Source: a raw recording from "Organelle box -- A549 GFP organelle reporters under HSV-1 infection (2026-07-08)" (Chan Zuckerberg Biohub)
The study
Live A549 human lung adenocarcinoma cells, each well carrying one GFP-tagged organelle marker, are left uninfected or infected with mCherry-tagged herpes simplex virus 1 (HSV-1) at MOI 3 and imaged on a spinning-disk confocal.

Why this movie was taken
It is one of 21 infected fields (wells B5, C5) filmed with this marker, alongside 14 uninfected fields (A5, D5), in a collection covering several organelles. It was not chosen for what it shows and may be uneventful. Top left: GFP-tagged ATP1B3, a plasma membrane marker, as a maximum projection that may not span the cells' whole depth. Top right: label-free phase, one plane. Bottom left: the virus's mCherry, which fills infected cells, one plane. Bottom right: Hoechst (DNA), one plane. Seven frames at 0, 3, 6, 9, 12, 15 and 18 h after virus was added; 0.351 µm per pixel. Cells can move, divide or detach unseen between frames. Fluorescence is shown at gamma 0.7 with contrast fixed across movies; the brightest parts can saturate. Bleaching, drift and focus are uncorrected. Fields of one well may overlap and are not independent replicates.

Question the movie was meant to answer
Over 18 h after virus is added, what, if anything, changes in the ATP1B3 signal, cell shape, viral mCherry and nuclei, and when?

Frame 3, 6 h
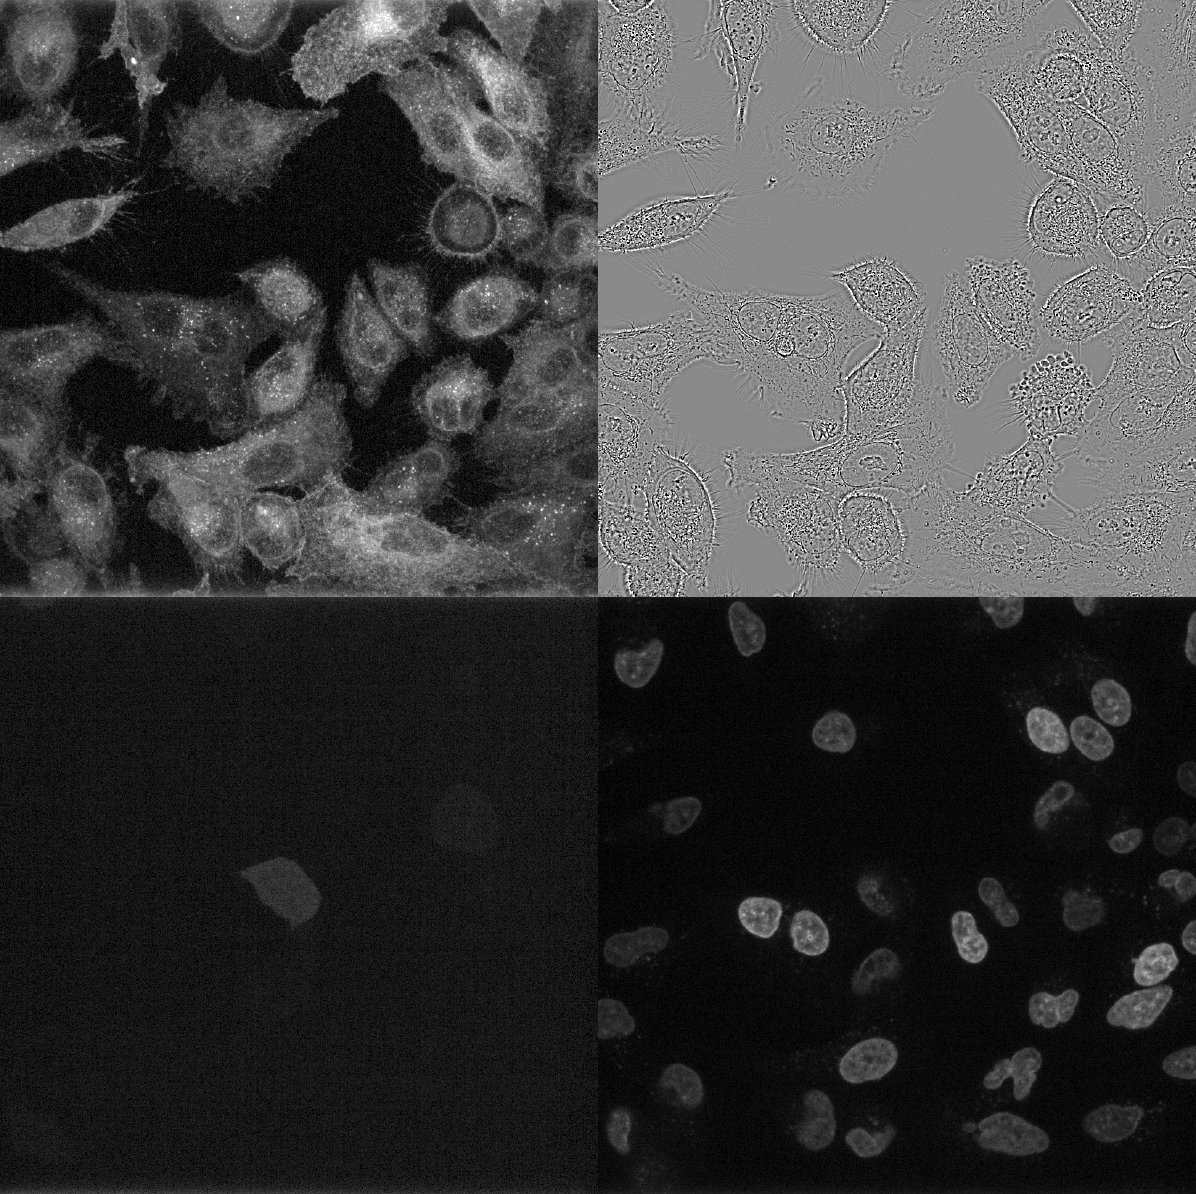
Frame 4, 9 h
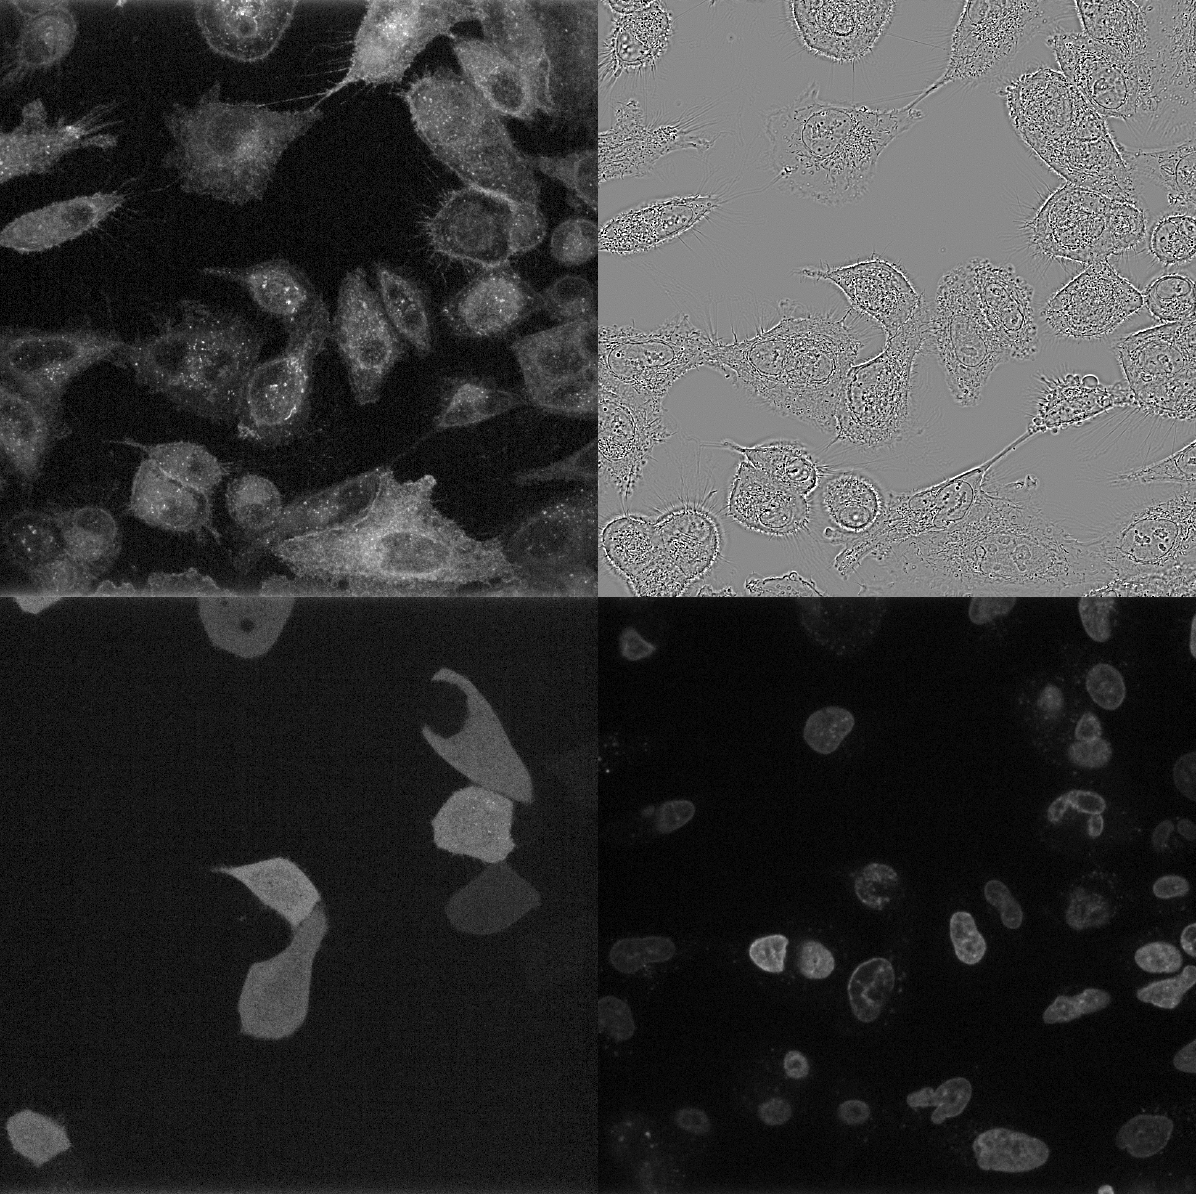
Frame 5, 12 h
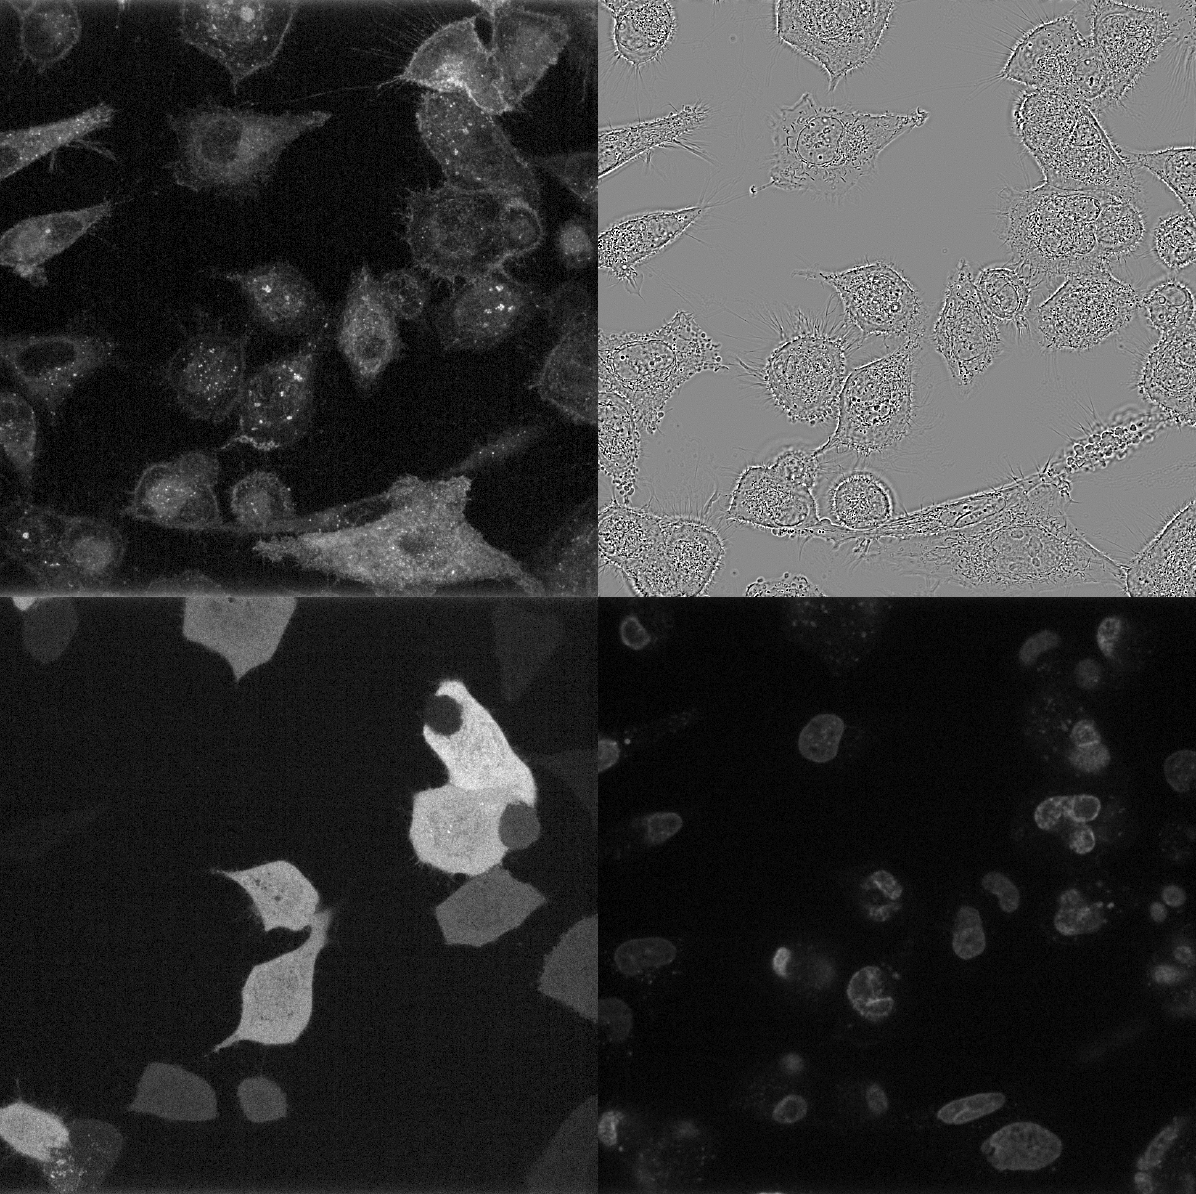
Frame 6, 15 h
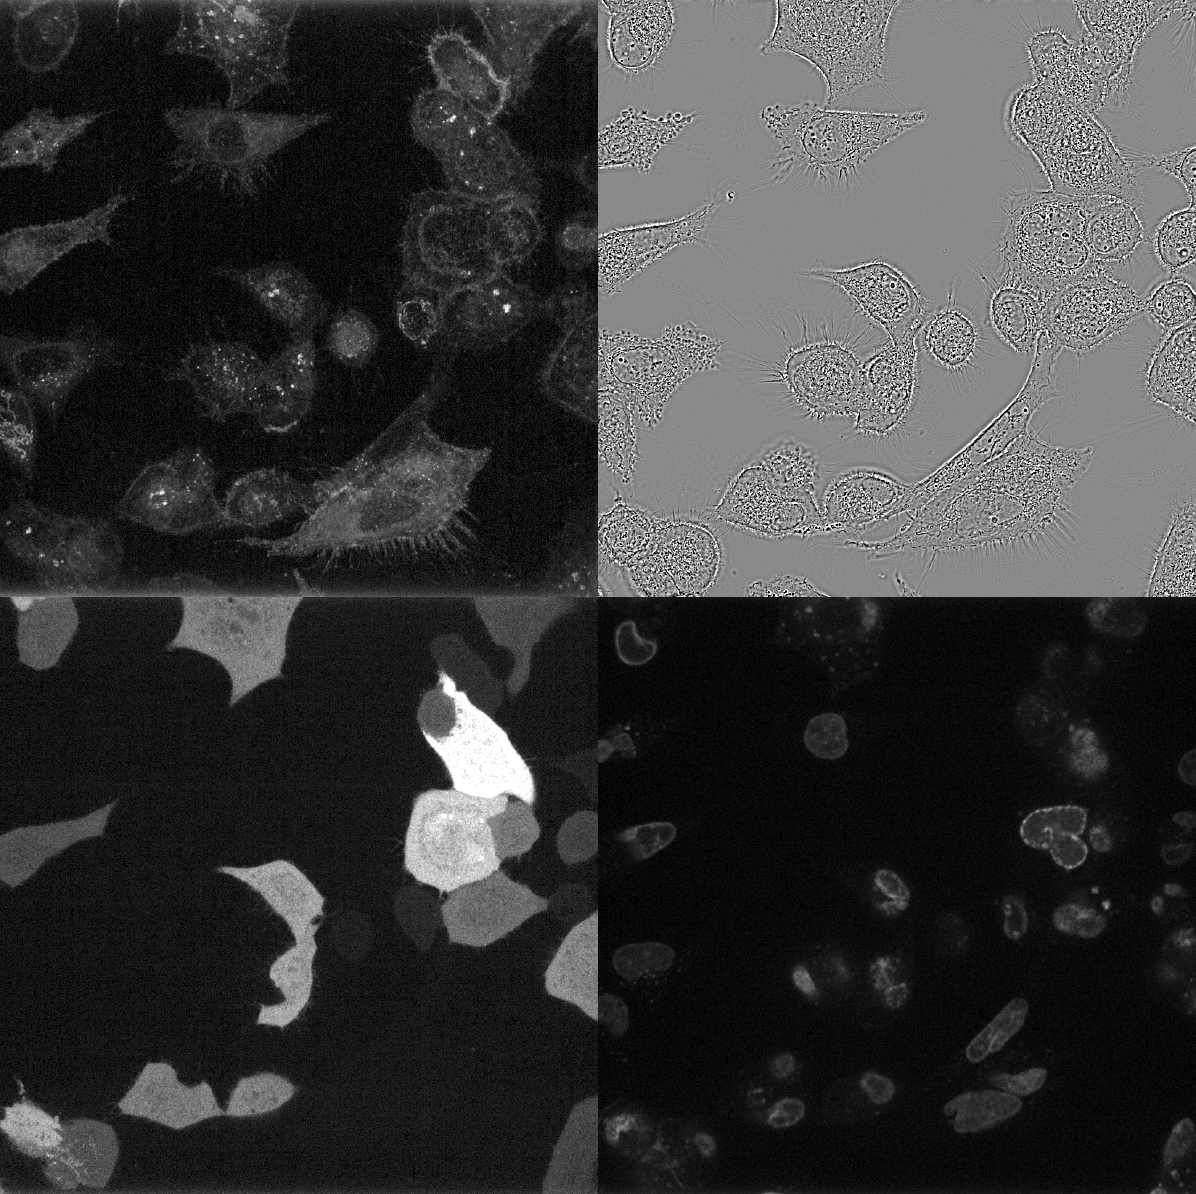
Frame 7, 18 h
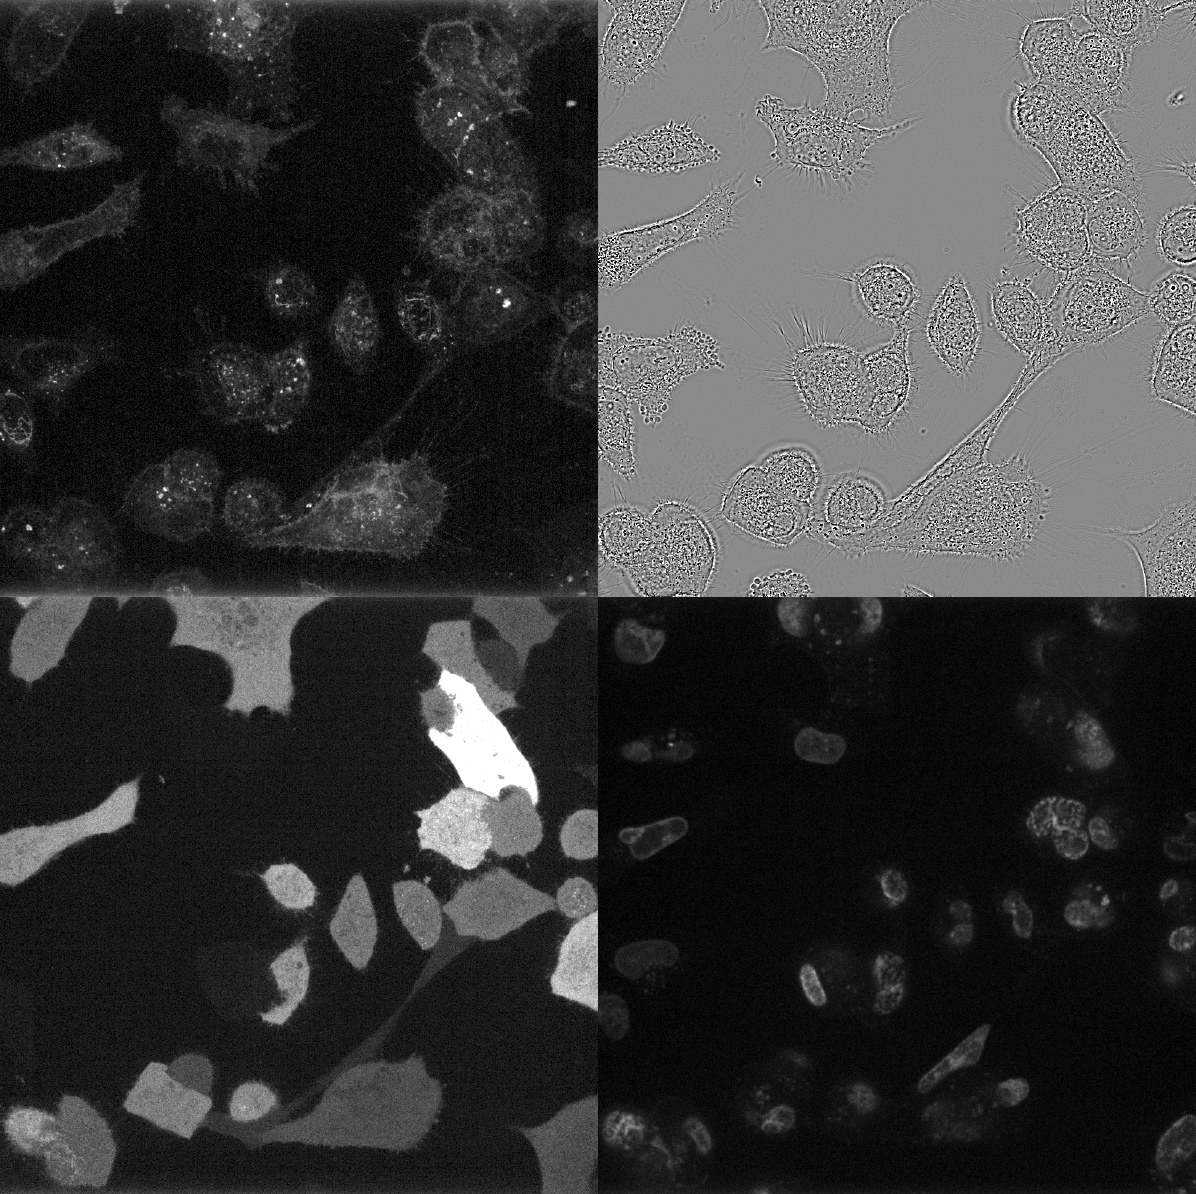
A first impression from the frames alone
Round, low-mCherry cells sit in pockets of the two brightest expressers and turn positive late: possible partial engulfment, with delayed expression. Seen: at 9 h one expresser curves around a round body with at most a trace of mCherry. At 12-15 h this body is a sharply bounded dim disc almost enclosed at the end of the now very bright cell, and its mCherry rises by 15-18 h. A second round, dimmer cell is pressed against the lower expresser from 12 h and also brightens. Inference: a rounded neighbour may be invaginated into the expresser (entosis-like), or may simply overlap it. Both bodies stay much dimmer than their hosts, which argues against open cytoplasmic fusion. Their late rise could be direct cell-to-cell viral spread or slow primary infection. Glare from the saturated host could account for some of the apparent rise.

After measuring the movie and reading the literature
Infected cells curve around neighbours that light later
In a culture given herpes virus, two rounded cells sit in notches of very bright infected neighbours and make viral red protein hours later, but both stay open on one side in the plane imaged, which looks more like close packing and ordinary late infection than one cell swallowing another.

The test that would settle engulfment, a z-section through each pocket, cannot be run: mCherry is one plane and GFP a maximum projection. A cell lying over or under another can look like a notch in such a plane, so the excerpting alone could produce part of this picture. The archive's 3D GFP and phase stacks could decide.

What is seen is real. Both named cells, 2 of 2, sit against the brightest expressers and become red later. The upper rises from 0.007 at 9 h to 0.056, 0.185 and 0.263 at 12, 15 and 18 h; the lower from 0.010 to 0.129, 0.293 and 0.325. Glare at similar distance from the host's free edge is below 0.009, so it does not explain the rise, though the 9 h trace is insecure. The upper body has more GFP and Hoechst than host cytoplasm, so it is probably a cell, but its Hoechst is faint after 9 h.

Engulfment is not supported in this plane. Both bodies face open background at each of 12, 15 and 18 h: 31%, 42% and 49% of directions for the upper, 49%, 54% and 60% for the lower, under every threshold tried. Against this reading, the upper body's host contact is high and does not fall between 9 h (65%) and 12 h (69%); it falls only afterwards, to 50%. The lower body was a separate round cell at 6 h. Two other expressers in this field turn concave against neighbours, and shallower contacts appear in 2 of 3 other infected movies. In 0 of 2 uninfected movies did I see such a pocket, but those cells stay flat and lack mCherry. The geometry may therefore depend on infection-related rounding; that is inference.

Late expression is ordinary. Positive area grows through 18 h in 4 of 4 infected movies. Twelve hand-placed late-lighting positions span 0.01 to 0.64 at 18 h, and the two bodies fall inside that range. Published imaging reports onset differing by more than 3 h (PMC5671993) and later waves at 8 and 11 h attributed to secondary infection (PMC6570482). Dim-positive area is enriched near bright cells (0.34 against 0.12 at 12 h). This fits local spread, but thin edges and clustering confound it, so spread and slow primary infection remain unseparated.

The best reading is close packing of rounding cells with staggered infection, about 82%. Only the notch geometry was not found described, and without evidence of closure it carries little weight. The counts cover two bodies in one field, and nothing wider is claimed.

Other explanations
1. Partial or transient entosis-like invasion: about 9%. For: U's three-sided pocket, about 69% contact at 12 h, steady from 9 h; none seen in uninfected fields. Against: open side in 2 of 2 bodies at 12-18 h and more open later; no closed membrane ring found, though a projection is a weak test. Not excluded above or below the plane.
2. Vacuole, nucleus or bleb of the host: about 5% for U. Against: GFP and 9 h Hoechst above host cytoplasm, outline bulging past the host. For: faint Hoechst after 9 h. L had its own phase outline and nucleus at 6 h.
3. Glare explains the rise: under 3% (sharp free edges).
4. Open fusion: under 3%; sharp intensity steps persist. A slow leak of mCherry through a small opening is not excluded.
Lower host's multi-part nucleus was already there at 0-3 h; upper host shows two touching nuclei at 9 h, origin unresolved.

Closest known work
PMC6570482 (passages opened): HSV-1 ICP4-YFP in fibroblasts, MOI 2; most onset at 1-4 h, later peaks at 8 and 11 h read as probable secondary infection. Same: late wave of reporter onset. Differs: cell type, reporter, no notches.
PMC5671993 (passages opened): mCherry HSV-1 in Vero cells at MOI 5; onset differs by more than 3 h. Same: asynchronous mCherry. Differs: Vero, no packing; monitored to about 10-12 h.
PMC9102690, PMC12524069, PMC10418304 (not opened; abstracts): entosis, one cell entering another and becoming enclosed. Same: round cell in a neighbour. Differs: closure, not shown here.
Left as new: only the particular notch geometry in HSV-1-infected A549, which I have not found described; searches for viral cell-in-cell found no HSV-1 case but cover open papers only.

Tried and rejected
My first ray test used a threshold that rose with body brightness and a background patch later covered by a cell; it overstated the fall in host contact. A check replaces it: U does not fall from 9 to 12 h, and L's 18 h value is unreliable. My earlier statement that L rises 'in the same way as isolated late cells' was unmeasured. I then measured 12 late-lighting positions, not all proven isolated: 18 h values range from 0.01 to 0.64, 7 of 12 at or above 0.3; the two bodies (0.26, 0.33) lie within that spread, but hand-placed windows make this rough. The 0.01 position may have missed its cell. The distance test split cells into fragments and is kept as a hint. GFP ring search was inconclusive.

